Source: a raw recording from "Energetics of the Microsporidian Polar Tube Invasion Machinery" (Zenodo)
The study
The authors film live spores of the microsporidian Anncaliia algerae in a germination (polar tube firing) assay. The polar tube is the parasite's invasion machinery. Medium viscosity is varied with the thickener methylcellulose at 0% (control), 0.5, 1, 2, 3 or 4%.

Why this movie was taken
It is one recording of many, spore 3 of the 3% condition; the collection was made to record polar tube firing at different medium viscosities. There is one panel and one greyscale channel of transmitted light, with no fluorescent marker; the exact contrast method is uncertain. Brightness reflects refraction and focus, not a label. The field is 63.3 by 36.9 µm (0.1524 µm per pixel), with 251 frames 7.59 ms apart (about 132 per second), from 0 to 1.90 s. Time 0 is only the clip start; the germination trigger, its timing and the temperature are unknown. The authors cropped the clip in space and time around one spore, but other spores and tubes may be in view. All frames are kept, with light smoothing and a fixed nonlinear contrast curve that boosts faint detail, so grey levels are not linear.

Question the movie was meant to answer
In 3% methylcellulose, what do the spore and any polar tube do over time, and how fast?

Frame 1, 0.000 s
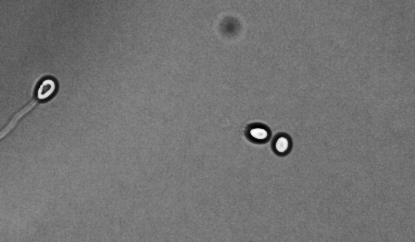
Anncaliia algerae spores are dormant, infectious cells built around a single-use injection device. A stiff wall of protein and chitin encloses the infectious sporoplasm with its nuclei, a posterior vacuole, the layered polaroplast membranes, and a polar tube coiled inside and anchored at the anterior end. In the usual model, germination raises internal pressure, probably through water influx and vacuole swelling. The wall gives way at its thin apex and the tube shoots out, thought to turn inside out as it goes. Cargo then travels through a tube many times longer than the spore, ideally into a host cell. Methylcellulose at 3% makes the surroundings more viscous, so the experiment asks how far external drag limits a process that must also push fluid and cargo through a narrow tube.

Here the system is caught in two states. The lone spore has already fired: a tube runs from one end out of view, and its core has lost refractility, leaving a bright rim around a darker centre, which suggests its contents have at least partly moved. The two neighbouring spores keep uniformly refractile interiors and show no clear tube, so they are probably still loaded. Slight roughness at the outer end of one is too ambiguous to call germination.

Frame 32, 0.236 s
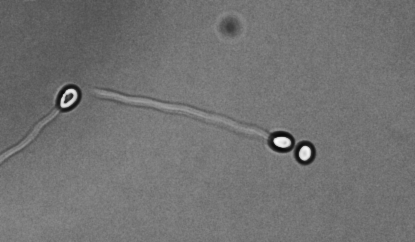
One of the paired spores is germinating, everting its polar tube from the end facing away from its neighbour. The roughness at that pole was probably the apex beginning to open.

Firing starts slowly and then accelerates. The tube is roughly 1.5 µm long by 0.076 s, 3.5 µm by 0.122 s, 8 µm by 0.160 s, 17 µm by 0.198 s and 27–28 µm by 0.236 s, so extension climbs from about 20 µm/s to about 300 µm/s despite the thickened medium. That matches the top speed reported for this species, up to 300 µm/s (PMC10468886). The slow start may reflect resistance at the apex or pressure still building; these frames cannot separate the two.

The firing spore's core stays brightly refractile while the tube is deployed. That alone does not show how much cargo is still inside: transport is thought to begin once the tube is about half extended (PMC10381864). The adjacent spore remains intact, so touching does not synchronise germination here. The already-fired spore and the pair shift together at about 16 µm/s, indicating shared drift rather than recoil.

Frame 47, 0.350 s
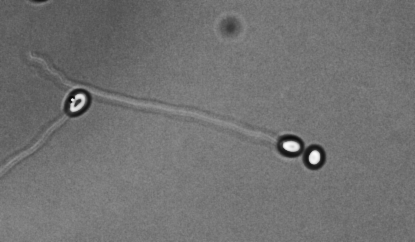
The polar tube leaves its fast phase and nearly stalls. It extends from about 27 to 34 µm by 0.258 s, at roughly 300 µm/s, then slows to about 37 µm by 0.289 s and 40–41 µm by 0.350 s, creeping at only tens of µm/s. Falling driving pressure, depletion of coiled tube, and greater resistance along a longer tube could each cause this. In other live imaging, a static phase follows rapid extension before cargo emerges.

The tip passes the spent spore and the tube bends beside it. Contact may have deflected it, but the steepest slowing follows that passage, so obstruction may contribute too. The distal segment is thinner and kinked, perhaps buckling as new tube meets resistance, although focus also affects its apparent width.

No cargo emerges at the tip. The firing spore keeps its refractile core, but that does not reveal how much sporoplasm has already entered the tube. All three spores continue drifting together; the adjacent one remains unfired.

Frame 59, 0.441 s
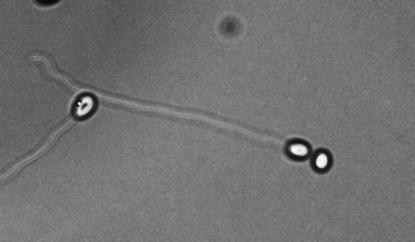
The polar tube is close to its final length for this phase, adding only about 1 µm in 0.09 s, roughly 10 µm/s. That is more than twentyfold below its peak, and it reaches about 41–42 µm. Relative to the drifting spores, the tip has barely advanced, while the distal segment has grown more sinuous and now hooks at its end. The last bit of tube is therefore probably being taken up by bending. Resistance at the tip or uneven drag in the methylcellulose could each do this, and the frames cannot separate them.

Rapid eversion has ended, and the firing spore keeps a bright core, marked only by a faint central grey spot that was already there at 0.350 s. No droplet emerges at the tip. This fits the static phase between tube deployment and cargo emergence, when sporoplasm is thought to be moving through the tube (PMC10381864); such internal flow would be invisible here, and a bright core does not rule it out. The tube's fading base is more likely defocus than thinning. The neighbour remains unfired.

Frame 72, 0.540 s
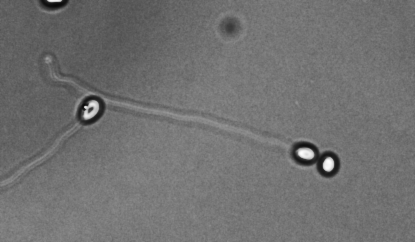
The polar tube has effectively stopped extending, and its distal end is now rearranging. Its traced length stays near 41 µm, with no growth I can resolve. Corrected for the shared drift, the tip shifts about 1 µm back toward the spent spore as the terminal hook opens and the bend behind it sharpens. The proximal tube and the spacing between spores barely change, so this looks like local bending or relaxation of a flexible end, not whole-tube retraction. Slow residual eversion absorbed by bending cannot be excluded.

From about 0.50 s the tip shows a small bright bead. It may be the first fluid or cargo reaching the opening, but a tube end tilting along the optical axis would look the same, and it is not yet growing clearly. The firing spore's core remains bright with its faint grey spot, which does not show whether sporoplasm is already moving down the tube. The touching neighbour is still unfired.

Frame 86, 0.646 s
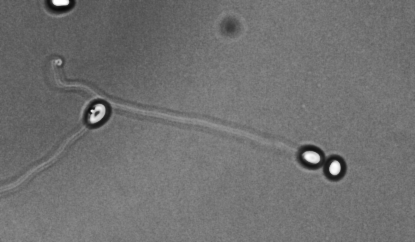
The polar tube's end creeps onward again while the rest holds its shape. Corrected for the shared drift of about 10 µm/s, the stretch between the firing spore and the spent one barely changes. Beyond the spent spore, the bend sharpens to nearly a right angle and the very end turns back toward the firing spore's side, moving the tip roughly 1 µm that way.

The visible tube traces about 1–1.5 µm longer, close to 10 µm/s. That favours slow residual eversion taken up by bending, but tube hidden along the optical axis and tilting into view would give the same gain.

The terminal bead now looks like a small ring about 1 µm across. A tiny curl or a tube end seen partly end-on explains it best; it does not swell as a droplet would.

The firing spore itself starts to swing, its long axis turning by about 7° while its neighbour stays still. The tube may be flexing at its anchored base, though the force is not visible. The core stays refractile, and the neighbour is unfired.

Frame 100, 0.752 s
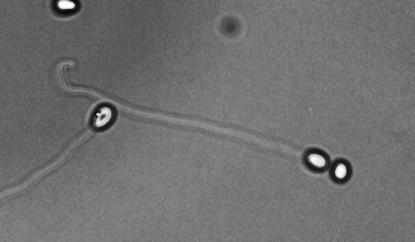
The polar tube's end is uncurling, and the bead-like ring now looks like tube rather than cargo. From about 0.684 s it opens progressively into a continuous hook, with no detached or swelling droplet. This favours a tiny curl or a tube end previously tilted along the optical axis.

Corrected for the shared drift, the tip moves roughly 1 µm toward the side of the firing spore, while the proximal tube barely changes. The visible tube traces about 1.3 µm longer, again near 10 µm/s. Slow residual eversion could be pushing the curved end along, but hidden tube tilting into view would give the same gain, perhaps with elastic relaxation contributing. Hooked, J-shaped tips are known from extruded tubes of this species (PMC10468886).

The firing spore keeps swinging: its long axis has turned a further 10° or so, past the line of its tube, while the neighbour's does not follow. The spore seems to pivot about the tube base, but what turns it cannot be seen. Its core stays refractile after about 0.4 s of near-pause, and the neighbour is still unfired.

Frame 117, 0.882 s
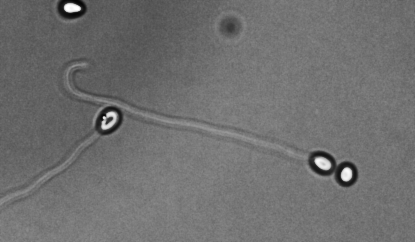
The polar tube's curled end continues to open into a wider, smoother hook. Corrected for the shared drift, now about 7–8 µm/s, the tip moves roughly 1.5 µm further toward the firing spore's side while the sharp bend behind it rounds out. The visible tube traces about 1 µm longer. Added to the two earlier steps, that is nearly 4 µm gained since 0.540 s, too much for unbending alone. Slow residual eversion or tube tilting into the focal plane must contribute, and these frames cannot separate them. In a 0% recording of another spore, the tube end also kept creeping forward during the pause, so the behaviour is not peculiar to thick medium.

The firing spore reaches its largest swing, its long axis about 18° from where it stood at 0.540 s, and begins to hold. Its grey central spot becomes clearer and more elongated from about 0.80 s. That could mark early rearrangement of contents, but the spore's turn and a focus change are at least as likely. No droplet appears at the tip, and the neighbour remains unfired.

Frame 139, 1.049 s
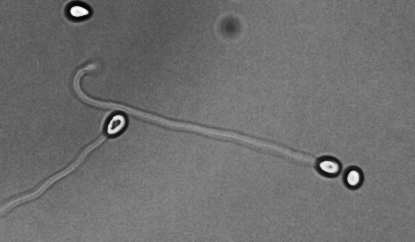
The polar tube remains in its near-pause, while the firing spore's interior is beginning to look different. Its grey central spot, faint and elongated at 0.882 s, becomes darker and more compact from about 0.965 s and sits slightly toward the pole away from the tube. This could mark contents starting to shift, a swelling posterior vacuole, or a void forming as cargo moves forward. However, the spore also swings back by about 14°, into the line of its tube, and the unfired neighbour's core dulls slightly too, so tilt or focus must contribute. Most of the core is still refractile, but that does not show whether cargo has begun to leave.

The visible tube peaks near 44–45 µm at about 0.96 s and then seems to lose about 1 µm. Its end turns brighter and blunter as it tips out of the focal plane, so this is hidden tube rather than retraction. Apart from that, the hook only rounds slightly, consistent with relaxation winding down, and there is no swelling that would mark cargo emergence.

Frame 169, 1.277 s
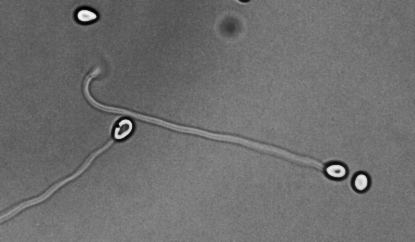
The firing spore's interior keeps changing while its polar tube stays in the near-pause. The central spot darkens and broadens from a faint smudge to a distinct patch roughly 0.8 µm long, still nearer the pole away from the tube. A low-index region enlarging there would fit a swelling posterior vacuole, or contents moving forward and leaving space behind; in another microsporidian the vacuole swells mainly after the tube is out (PMC10381864). The neighbour's core becomes more uniform over the same time, which favours a change specific to the fired spore. A similar patch grows in a spore fired at 0% during its pause. However, every spore's dark rim thins and the tube sharpens, so a shared focus shift exaggerates it. The remaining bright core does not show that cargo is still inside.

The tube's end is leaving the focal plane. Its sharp part retreats about 1 µm, while faint, widely spaced edges appear beyond it by about 1.2 s, as expected of tube continuing out of focus. The proximal tube holds its shape, and no droplet emerges. Drift is now about 6 µm/s, and the neighbour remains unfired.

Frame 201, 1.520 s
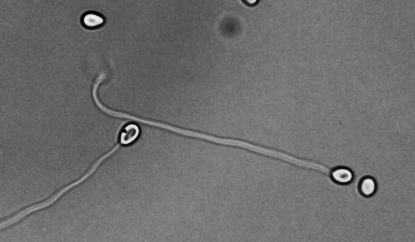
The polar tube stays deployed, with the near-pause now about 1.2 s old, and its end points increasingly out of the focal plane. Corrected for a shared drift of about 5 µm/s, the hook becomes shallower while the proximal tube holds its course and the in-focus length stays near 42 µm. Beyond the sharp tip, the faint edges now form a pair about 4 µm apart with a brighter band between them. That is what a thin tube looks like when defocused, so the tube most likely continues there, and its true length cannot be read. Slow elastic relaxation, rotation along the optical axis or residual eversion could each move this end. No distinct droplet is visible.

Inside the firing spore, the dark patch lengthens from about 0.8 to 1.1 µm without becoming clearly darker. This could reflect vacuole swelling or forward movement of contents, and the neighbour, seen in the same focus, shows nothing like it. The tube's edges sharpen as well, so focus still contributes. The surrounding core remains refractile, and the neighbour still shows no tube.

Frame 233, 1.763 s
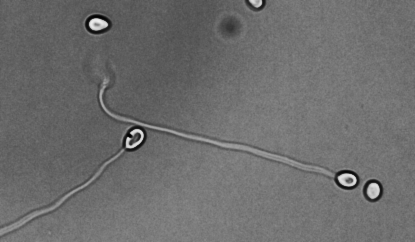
The firing spore's interior continues to reorganise while its polar tube stays deployed, about 1.4 s into the near-pause. The dark patch grows to roughly 1.3 by 0.9 µm, and changes from fairly uniform to mottled, with a paler grey area beside a darker spot. It remains nearer the pole away from the tube. This would fit a swelling posterior vacuole or a space opening as contents move forward, but neither can be identified without a marker. The neighbour stays unfired and nearly uniform, so focus alone explains this poorly, though the patch's texture varies from frame to frame. The surrounding core is still refractile, which does not show how much sporoplasm has already entered the tube.

The in-focus tube stays near 42 µm and its outer bend hardly shifts against a drift of about 4 µm/s. The out-of-focus part beyond the tip becomes clearer and reaches somewhat farther than at 1.5 s, still as a pair of soft edges around a brighter band. Tube tilting or creeping onward would explain it. Nothing there rounds up into a droplet, so no cargo has emerged yet.

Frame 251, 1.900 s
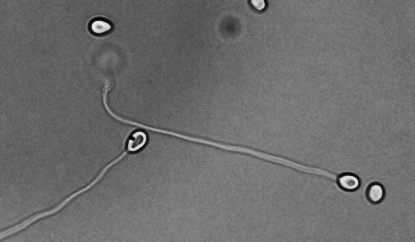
The fired tube very probably begins to deliver its cargo in the last three frames. The out-of-focus tube end hardly changes until 1.875 s. From 1.882 s a round, bright-centred body with a dark ring 4–5 µm across appears at that end, and its contrast rises steeply in each frame to 1.900 s. It forms in place and does not drift in from elsewhere, which argues against a passing particle. In other recordings at 0, 0.5, 1 and 3% methylcellulose, a round droplet appears at the tube end in just this way, within a few frames after a long pause. In another microsporidian, sporoplasm likewise becomes spherical as it emerges (PMC10931468). Defocus enlarges the apparent size, and without a marker the droplet cannot be proven to hold nuclei.

The firing spore shows no sudden change: its posterior-side dark patch stays about 1.3 µm long and the surrounding core remains refractile. That does not contradict delivery, because a spore in the 0% recording keeps a bright core and dark patch after its droplet is out.

The tube otherwise holds its course, so emergence comes about 1.5 s after rapid eversion ended. The neighbour remains unfired.

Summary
A microsporidian spore stores its polar tube coiled inside a stiff wall. Germination is thought to build internal pressure that everts the tube, making a conduit for the sporoplasm.

Here one of two touching spores is just opening at 0 s. Its tube reaches about 1.5 µm by 0.076 s, 8 µm by 0.160 s and 27–28 µm by 0.236 s. It slows after about 0.258 s (34 µm) and nearly stops at 41–42 µm by 0.441 s. A near-pause of about 1.5 s follows. Its distal end curls and creeps to a visible 44–45 µm by about 0.96 s, then tips out of focus, while the proximal tube barely changes shape.

During the pause the firing spore swings by about 18° and back, and a dark patch becomes distinct in its core from about 1 s, reaching about 1.3 µm. From 1.882 s a round body with a bright centre appears at the out-of-focus tube end, very probably emerging cargo. The neighbour never fires. A third spore had already fired before the clip. All the spores drift together, slowing from about 16 to 4 µm/s.

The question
The movie answers the question largely. The spore everts a tube to about 41 µm in roughly 0.3–0.4 s, peaking near 300 µm/s between about 0.2 and 0.258 s, the top speed reported for this species (PMC10468886). Extension falls to about 10 µm/s by 0.441 s; a similar slow gain follows from 0.540 to about 0.96 s, through residual eversion or tilt. Probable cargo emergence starts about 1.9 s after the tube first shows; the whole process takes about 1.6 s in earlier imaging of this species (PMC10468886). Frames from 0 to 0.350 s show firing and slowing, 0.441–1.875 s the near-pause, and 1.882–1.900 s the droplet.

The exact start is uncertain because the apex is already opening at 0 s, and lengths are projections that miss out-of-focus tube. The tip passes the spent spore as it slows, so contact may contribute. The clip ends before the droplet finishes forming. One spore cannot show what viscosity changed.

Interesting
The body at the tube end matches the droplets that form at tube ends in recordings at 0, 0.5, 1 and 3% methylcellulose: it rises from nothing in three frames and stays in place. Confidence that it is emerging cargo is high; that it is sporoplasm with nuclei is moderate, for lack of a marker. Longer recordings with nuclear and membrane dyes would show what it carries.

The firing spore's dark patch enlarges during the pause. It could be posterior vacuole swelling or space left by advancing contents. A 0% spore develops the same patch and keeps a bright core after its droplet is out, so the bright core is no sign that cargo stayed behind. Confidence that the change is biological is moderate: focus shifts during the clip, and a spore without a visible tube, entering from above, also shows a faint grey centre. Labelled membranes or quantitative phase imaging would test this.

The distal tube curls, lengthens by up to 4 µm in view and unbends, while the spore swings about its tube base. Residual eversion against drag, elastic recoil and tilt are all possible. The movements are clear; the mechanism is uncertain. Three-dimensional tracking across methylcellulose concentrations, plus bending tests on fired tubes, would help separate them.

